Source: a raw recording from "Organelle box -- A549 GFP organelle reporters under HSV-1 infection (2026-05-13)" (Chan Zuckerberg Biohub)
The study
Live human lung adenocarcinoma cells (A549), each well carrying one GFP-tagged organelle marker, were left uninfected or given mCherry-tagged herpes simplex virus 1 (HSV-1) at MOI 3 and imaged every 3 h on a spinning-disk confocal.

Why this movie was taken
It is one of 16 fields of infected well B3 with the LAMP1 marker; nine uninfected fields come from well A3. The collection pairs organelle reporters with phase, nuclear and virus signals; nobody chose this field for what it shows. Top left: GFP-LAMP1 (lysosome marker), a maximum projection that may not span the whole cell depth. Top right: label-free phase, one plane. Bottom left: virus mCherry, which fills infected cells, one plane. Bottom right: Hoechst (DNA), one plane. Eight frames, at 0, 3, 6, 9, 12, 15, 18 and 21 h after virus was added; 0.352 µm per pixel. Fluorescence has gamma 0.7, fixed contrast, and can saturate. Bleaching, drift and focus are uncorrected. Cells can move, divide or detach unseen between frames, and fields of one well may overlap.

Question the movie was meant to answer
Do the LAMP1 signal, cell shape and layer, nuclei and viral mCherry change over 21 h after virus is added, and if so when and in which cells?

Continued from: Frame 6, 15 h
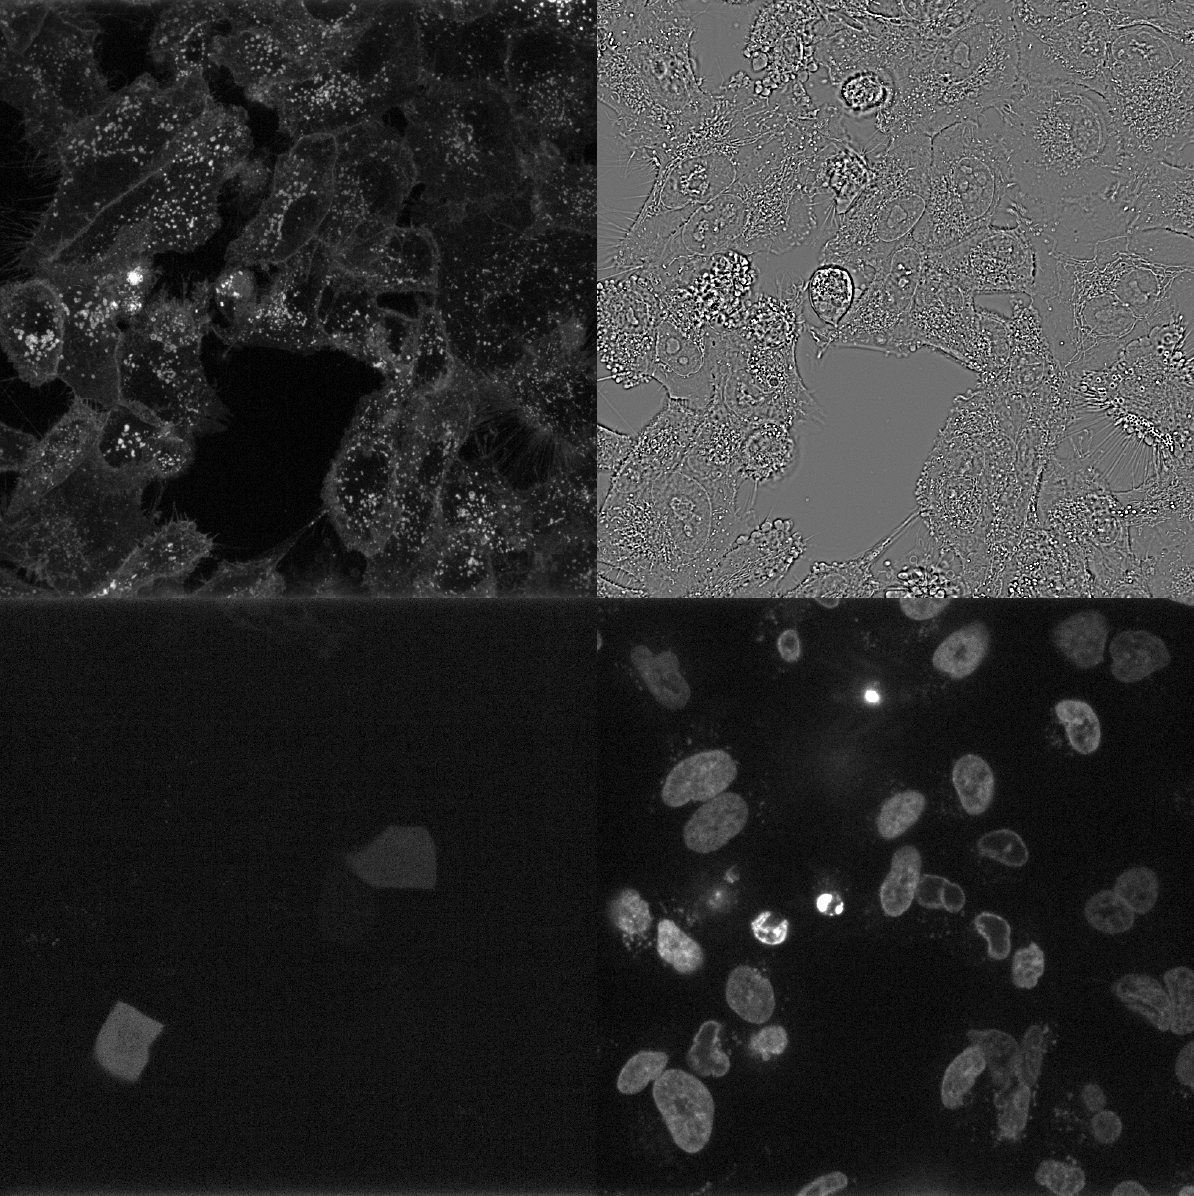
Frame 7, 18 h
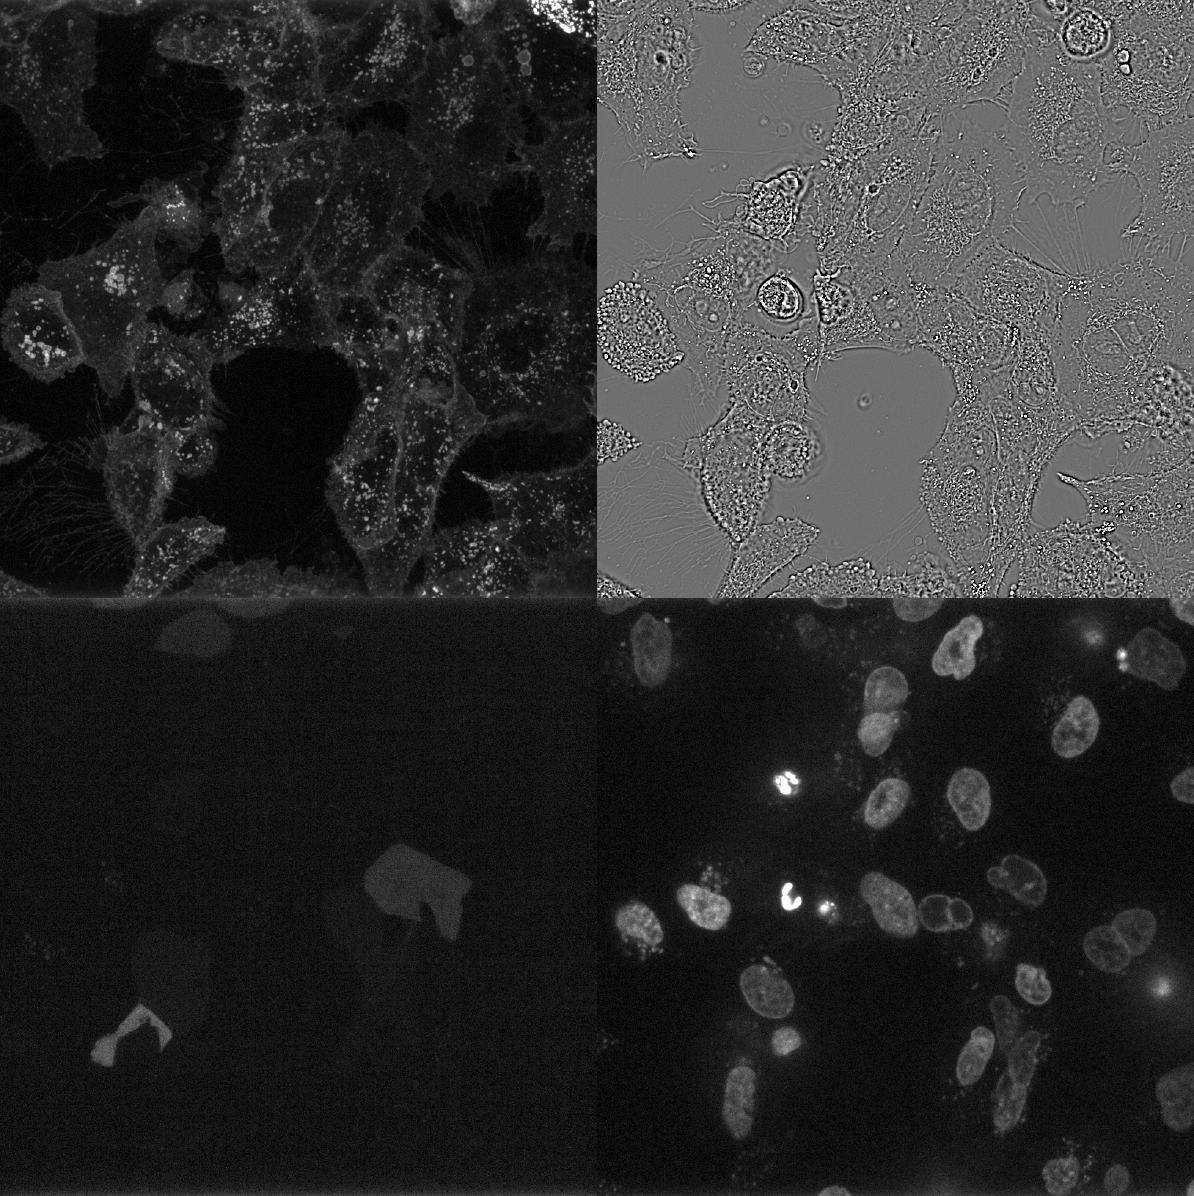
Viral expression is spreading to more cells, while the sheet breaks up faster than migration can repair it: bare area jumps from about 14% to 25% of the field. The right-hand reporter cell holds nearly the same mCherry as at 15 h, so its reporter has levelled off, and it keeps a hollow, now budded nucleus; its dimmer neighbour retains its two-lobed rim of DNA, consistent with persisting replication compartments. A cell beside the larger gap is newly, faintly positive, and the upper-edge signal has become several distinctly filled cells. The one by the gap still has a textured nucleus, so detectable reporter need not wait for obvious hollowing. A compact cell at the left edge is barely above background.

The brightest cell has shrunk to a curved strip of mCherry between neighbours, and its hollow nucleus is no longer visible there; it probably contracted, was overlapped or partly left the plane. The hollow nucleus with marginal reporter is also gone from view, with a small speckled DNA mass in its place inside a now faintly positive area; it may be its remains or the nucleus partly out of plane.

Wide openings have replaced spread cells at the left, exposing long retraction fibres. Cells with condensed DNA and little or no mCherry still suggest apoptosis. Surviving cells, including the right-hand reporter cell, keep punctate LAMP1, so lysosomes are not generally lost.

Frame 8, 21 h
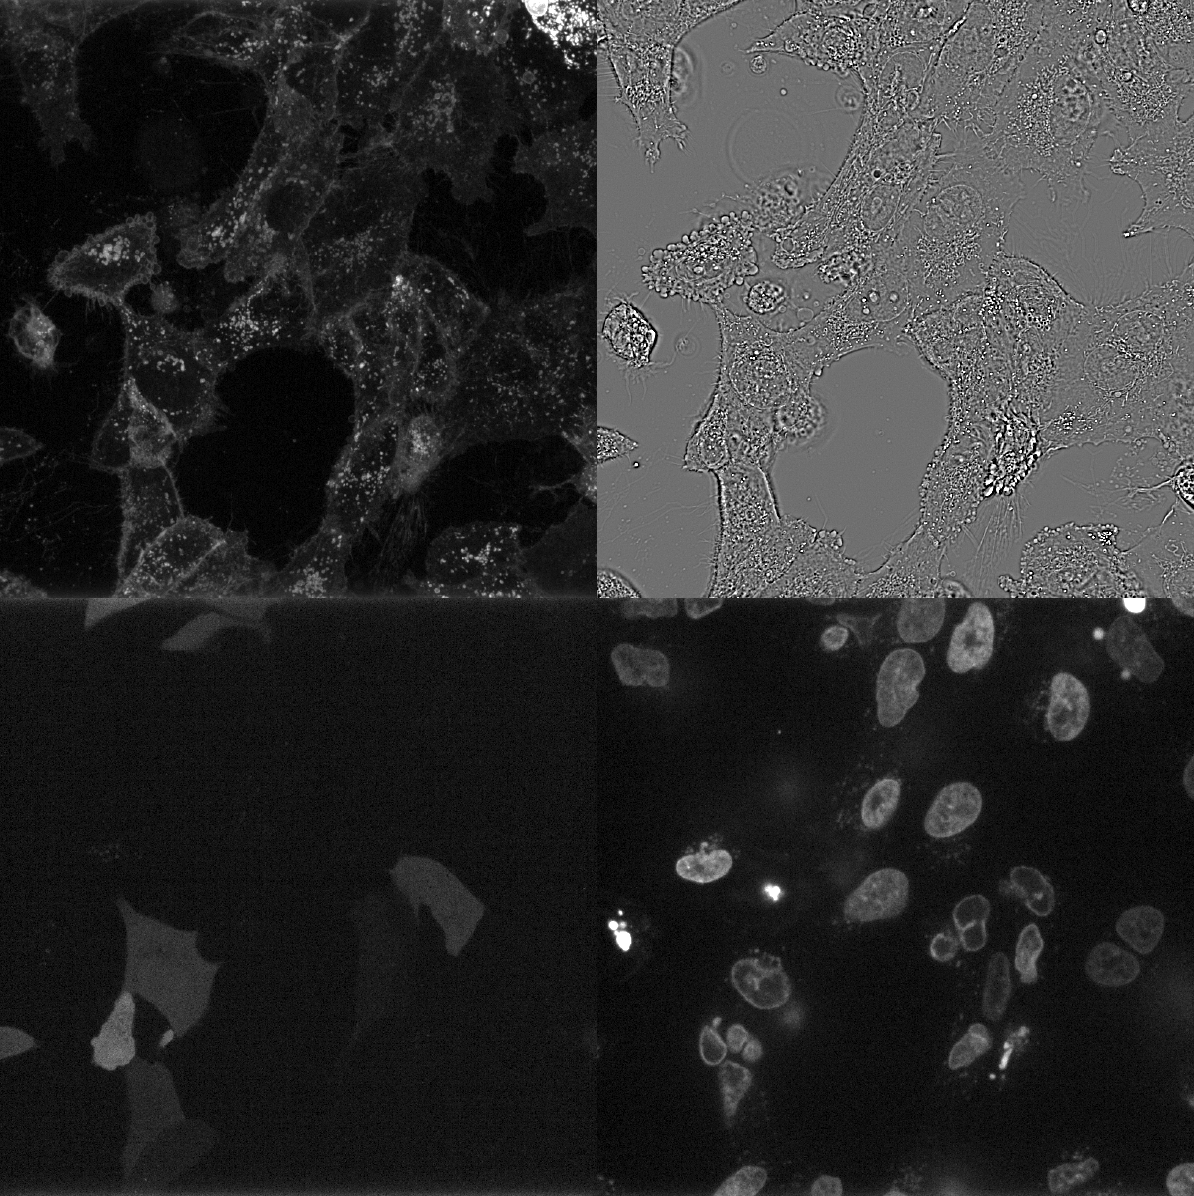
Infection advances to nuclear takeover in more cells, while mCherry-negative neighbours die and the sheet opens further, to about a third of the field. The cell beside the larger gap, faintly positive with textured chromatin at 18 h, is now about six times brighter, and its nucleus has hollowed to a DNA rim with internal strands. Here reporter came before visible remodelling, probably as replication compartments grew. The brightest cell again shows a hollow, budded nucleus, so at 18 h it was more likely overlapped or out of plane than lost. The right-hand pair keeps hollow nuclei. The left-edge cell, barely detectable at 18 h, now fills with mCherry, two cells below the brightest one are newly positive, and upper-edge cells have brightened; late entry, slower expression or spread could explain this.

At the left, an mCherry-negative cell with coarse lysosomes and intact DNA has shrunk into a compact body with dense DNA fragments, probably apoptosis. Right of the larger gap, another has collapsed around condensed DNA, leaving retraction fibres; it lies where the nuclei once joined by a DNA thread were at 18 h, so those already abnormal cells have probably died. A third has retracted and blebbed, but its nucleus is intact. Most reporter-positive cells stay spread, with LAMP1 puncta.

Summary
Lysosomes, adhesion and nuclei here report how an epithelial sheet copes as HSV-1 takes over individual cells. At 0–3 h no virus is detectable, LAMP1 compartments are abundant and cells crawl into bare gaps. From 6–9 h some cells thicken and retract, and openings form while mCherry stays dark. Reporter appears in three cells at 12 h, two of them barely. By 15 h these three have hollowed nuclei with Hoechst at the rim, as expected when viral replication compartments push chromatin outward [PMC6832731], and the upper edge is faintly positive. More cells turn positive at 18–21 h, and one by the larger gap hollows only after its reporter appears. Meanwhile mCherry-negative cells round up, bleb and contain condensed or fragmented DNA, clearly from 15 h. Survivors keep migrating, but detachment wins: bare area falls from 17% of the field at 0 h to 8% at 6 h, then rises to 34% by 21 h. Lysosomes persist in most attached cells, infected or not, though they cluster coarsely in some, probably through inward transport or cell contraction.

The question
Yes for virus, nuclei and layer; LAMP1 shows no clear virus effect. Viral mCherry is absent through 9 h, faint in three cells at 12 h and present in about nine by 21 h. The four positive cells that can be followed best hollow by 15–21 h; such strongly rimmed nuclei were not found in three uninfected fields at 15–21 h. The layer opens from 6–9 h, severely at 18–21 h, but early shape change is not confined to cells later seen to be positive. In the uninfected fields bare area instead fell over 21 h (49 to 15%, 31 to 10%, 27 to 4%), while two other infected fields opened after 3–6 h, so sheet breakup goes with infection, though these are one well each and started at different densities. LAMP1 signal per cell area falls by about a third, but as much in uninfected cells, so bleaching or culture time is likelier than lysosome loss; clustering is patchy and confounded by cell thickness.

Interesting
1. Condensed, fragmented DNA occurs in mCherry-negative cells, whereas most positive cells stay attached. HSV-1 infection first triggers and then suppresses apoptosis [PMC3185536], so abortively infected neighbours may die while productive infection protects. But uninfected fields also contain dying cells and mitoses with compact DNA, and counts do not separate the wells. Moderate confidence in the pattern, low in the cause. Test with a caspase-3 reporter, ICP4 staining and a caspase inhibitor in both wells.

2. Few cells are positive at 12 h, although MOI 3 predicts that about 95% receive virus if the titre applies to A549, and positive cells at 21 h partly adjoin one another. Abortive infection is plausible: in fibroblasts at MOI 2, 45% had no detectable ICP4 at 5 h although most cells exposed to virus carried some viral transcripts [PMC6570482]. Slow infection or spread could also contribute. Low confidence in spread. Test by blocking secondary infection with neutralising antibody and staining ICP4 early.

3. Reporter and hollowing vary in order: the gap cell glows first, while a bilobed nucleus at 12 h already has dark interiors with its reporter barely detectable, and another nucleus is fully hollow at 15 h with marginal reporter. Reporter timing may not track genome replication. Moderate confidence for the gap cell, lower for the others. Test with fluorescent ICP8, shorter intervals and a polymerase inhibitor.

